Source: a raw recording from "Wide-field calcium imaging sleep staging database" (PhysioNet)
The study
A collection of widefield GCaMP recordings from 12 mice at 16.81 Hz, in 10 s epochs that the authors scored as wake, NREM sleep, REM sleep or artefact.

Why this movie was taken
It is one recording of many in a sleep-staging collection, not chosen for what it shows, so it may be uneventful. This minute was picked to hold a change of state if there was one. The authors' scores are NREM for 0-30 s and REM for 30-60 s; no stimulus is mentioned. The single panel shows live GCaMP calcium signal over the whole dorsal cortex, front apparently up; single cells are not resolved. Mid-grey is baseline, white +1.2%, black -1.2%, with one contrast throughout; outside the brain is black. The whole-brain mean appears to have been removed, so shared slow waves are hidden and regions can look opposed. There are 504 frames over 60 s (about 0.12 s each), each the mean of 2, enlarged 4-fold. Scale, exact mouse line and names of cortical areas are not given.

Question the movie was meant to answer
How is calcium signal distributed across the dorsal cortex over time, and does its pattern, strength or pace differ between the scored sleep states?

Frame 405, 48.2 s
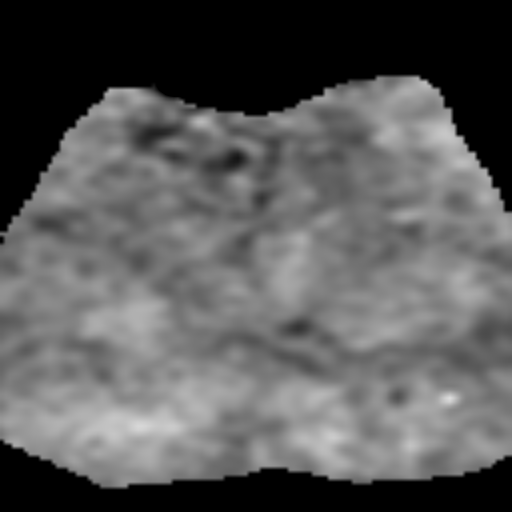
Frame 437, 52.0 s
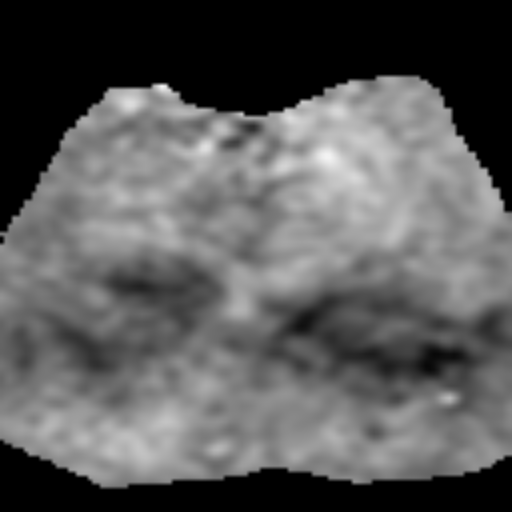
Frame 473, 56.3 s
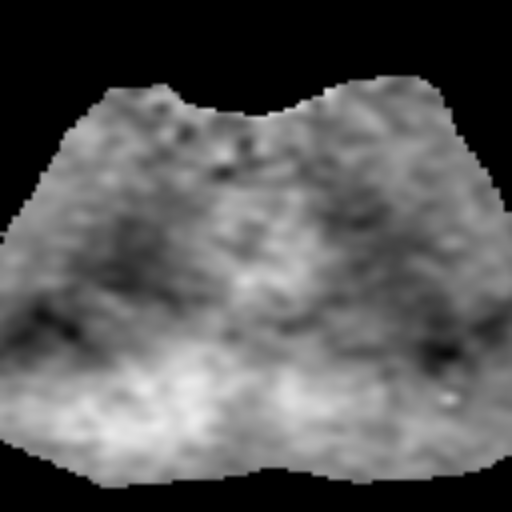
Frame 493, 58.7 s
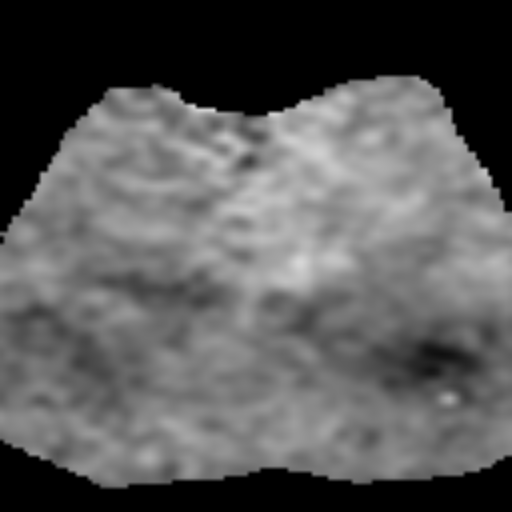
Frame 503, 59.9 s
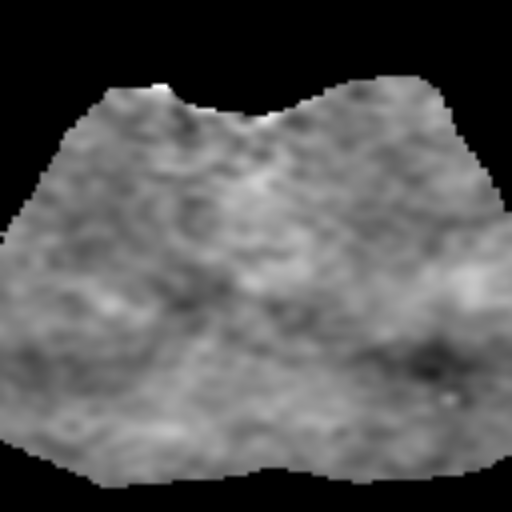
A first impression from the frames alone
The sustained late-REM activity appears to migrate from lateral to medial posterior cortex over about 10 s. Seen: around 47-49.5 s the strongest posterior activity lies in the left lateral posterior area, close to where the NREM pulses occur. At 51.3 s it lies slightly more medially, at 56.3-56.4 s clearly more medially with strong right-sided participation, and at 58.1 s the remaining focus sits beside the left midline. Inference: the roughly 11 s episode may not be one prolonged NREM-type pulse. It may be a slow recruitment of medial visual and retrosplenial cortex, either as a slow travelling wave or as a handover from visual drive to a retrosplenial network. Known: published mouse imaging (PMC9653484) reports retrosplenial and visual dominance in REM. The background gives no such slow shift within a bout.

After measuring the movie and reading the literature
REM activity recruits the midline late, without migrating
In one episode of dream (REM) sleep in one mouse, the outer visual cortex brightened about three seconds before the midline on both sides, but both then stayed bright together for about seven seconds, so the activity widened rather than moved, and other REM episodes mostly showed a different order.

What could not be tested comes first: there is no raw signal before mean removal, no blood-volume reference, and no EEG, EMG or eye record in this material. Cause and cortical area identity are therefore inferred or open.

Late in this scored REM bout the back of the cortex brightens for about 12 s, from roughly 46 to 58 s, on both sides. The first reader saw it move from lateral visual cortex to the midline over about 10 s. That is only partly right.

What is seen is an order of onset. Lateral columns reach half their final level at about 46 s, medial visual columns at about 47.5 s and the midline at about 49.5 s, in both hemispheres. The order survives all 81 window choices tried, and a null in which all areas rise together almost never gives it on both sides, although the episode was picked after being seen. Removing a uniform mean cannot create it, since the medial-minus-lateral difference changes too; a pixel-wise regression might.

What is not seen is migration. After 50 s the centroid stops moving inward, lateral cortex stays bright and peaks at about 56 s, and all areas switch off within about half a second. The pattern widens, holds and ends. A handover from visual to retrosplenial cortex is rejected. Slow recruitment of medial cortex is supported, over about 3.5 s. Whether a wave or two steps produced it cannot be told: my model comparison favoured two steps, but simulated waves often gave the same answer.

Counts speak against a general rule. Of six rises in REM-scored time that could be measured on both sides, one is lateral-first (this one), four are medial-first and one is mixed. Over all states, 4 of 16 are lateral-first, about chance, and three of those four lie outside REM in the same mouse. None of three other REM movies repeats it robustly; an apparent match in Ms11 held in only 9 of 81 window choices. The medial-minus-lateral dip at 46-49 s is itself ordinary for this movie, and an earlier-type lateral pulse overlapping a broader episode remains possible.

The record has no paper. The nearest paper I opened, PMC9653484, already reports retrosplenial and visual dominance in mouse REM and spread that often starts in retrosplenial cortex, the direction of most REM rises here. Blood volume in REM is also reported to start there (PMC13408869). What is left as new is a single reversed example in one mouse, a lead and no more.

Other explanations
1. Overlap of a lateral pulse, like the isolated left ones at 0-36 s, with a broader episode starting a little later: about 25%. For: same place, no replication, order at chance across 16 rises. Against: the right side has the same order.
2. Slow travelling wave versus two-step recruitment: not decidable here. Real data fit mixing of two time courses better than one delay (98.3 vs 94.2%), and columns x 43-53 rise more slowly than either end. But my positive control failed to separate them: simulated waves with noise also favour mixing in 70% of runs, the data's gap (0.029; 0.983 vs 0.954 with lighter smoothing) lies inside both simulated ranges (wave -0.025 to 0.061, two-step 0.011 to 0.079), and the fitted delay (0.045 s/px) is nearer the wave (0.055) than the two-step (0.005).
3. Residual blood-volume change or midline sinus: about 15%. For: blood volume lags neurons by 1.2-1.5 s (PMC7758068); no reflectance channel. Against: published REM blood-volume spread starts in retrosplenial cortex (PMC13408869); the gradient extends well off the midline.
4. Mean removal by pixel-wise regression: about 10%; uniform subtraction cannot create the order, regression might.
5. Handover from visual to retrosplenial cortex: rejected (about 2%); lateral activity does not fall.
6. Late true NREM-to-REM change: NREM-template similarity is 0.59-0.83 at 30-44 s and 0.04 at 48-51 s. Compatible with any of the above; untestable without EEG/EMG.

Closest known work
Nearest: PMC9653484 (opened, passages read), mouse cortex-wide calcium imaging with global signal regressed out. Same: retrosplenial and visual dominance in REM. Differs: it says REM activation often spreads starting from retrosplenial cortex (text citing Fig. 4c, Supplementary Fig. 13, Movies 4-5; not viewable here). The medial-first rises (4 of 6 REM rises here) are in the same direction as that text; the main event is the reverse. What is left as new is one lateral-first example.
PMC13408869 (opened, passages read): REM blood volume starts in retrosplenial cortex and spreads forward over about 15 s. Differs: vascular, opposite start.
PMC7758068 (opened, passages read): neural-to-blood lag in sleep; bears on the vascular rival only.
PMC8219679 (abstract only): hippocampus-retrosplenial coupling in phasic REM in rats; no spatial sequence in the abstract.

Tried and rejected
Centroid drift over the full episode: within the movie's normal range and absent in the plateau. The 46-59 s shuffle returned NaN because some frames had no positive signal; its P is discarded. Wave-versus-two-step fit: failed its own positive control, so no longer used as evidence. Cross-correlation lag: +0.59 s (lateral leads) over 46-59 s, -2.5 s within the plateau, 0 over 0-30 s, -2.97 s over 30-45 s; no stable lag. Ms11 match: not robust. Medial-minus-lateral dip as a special feature: ordinary. Averaging of 2 raw frames (0.12 s) and smoothing (0.4-0.5 s) are too short to create a 3.5 s gradient. The display of selected stills did exaggerate a steady drift.

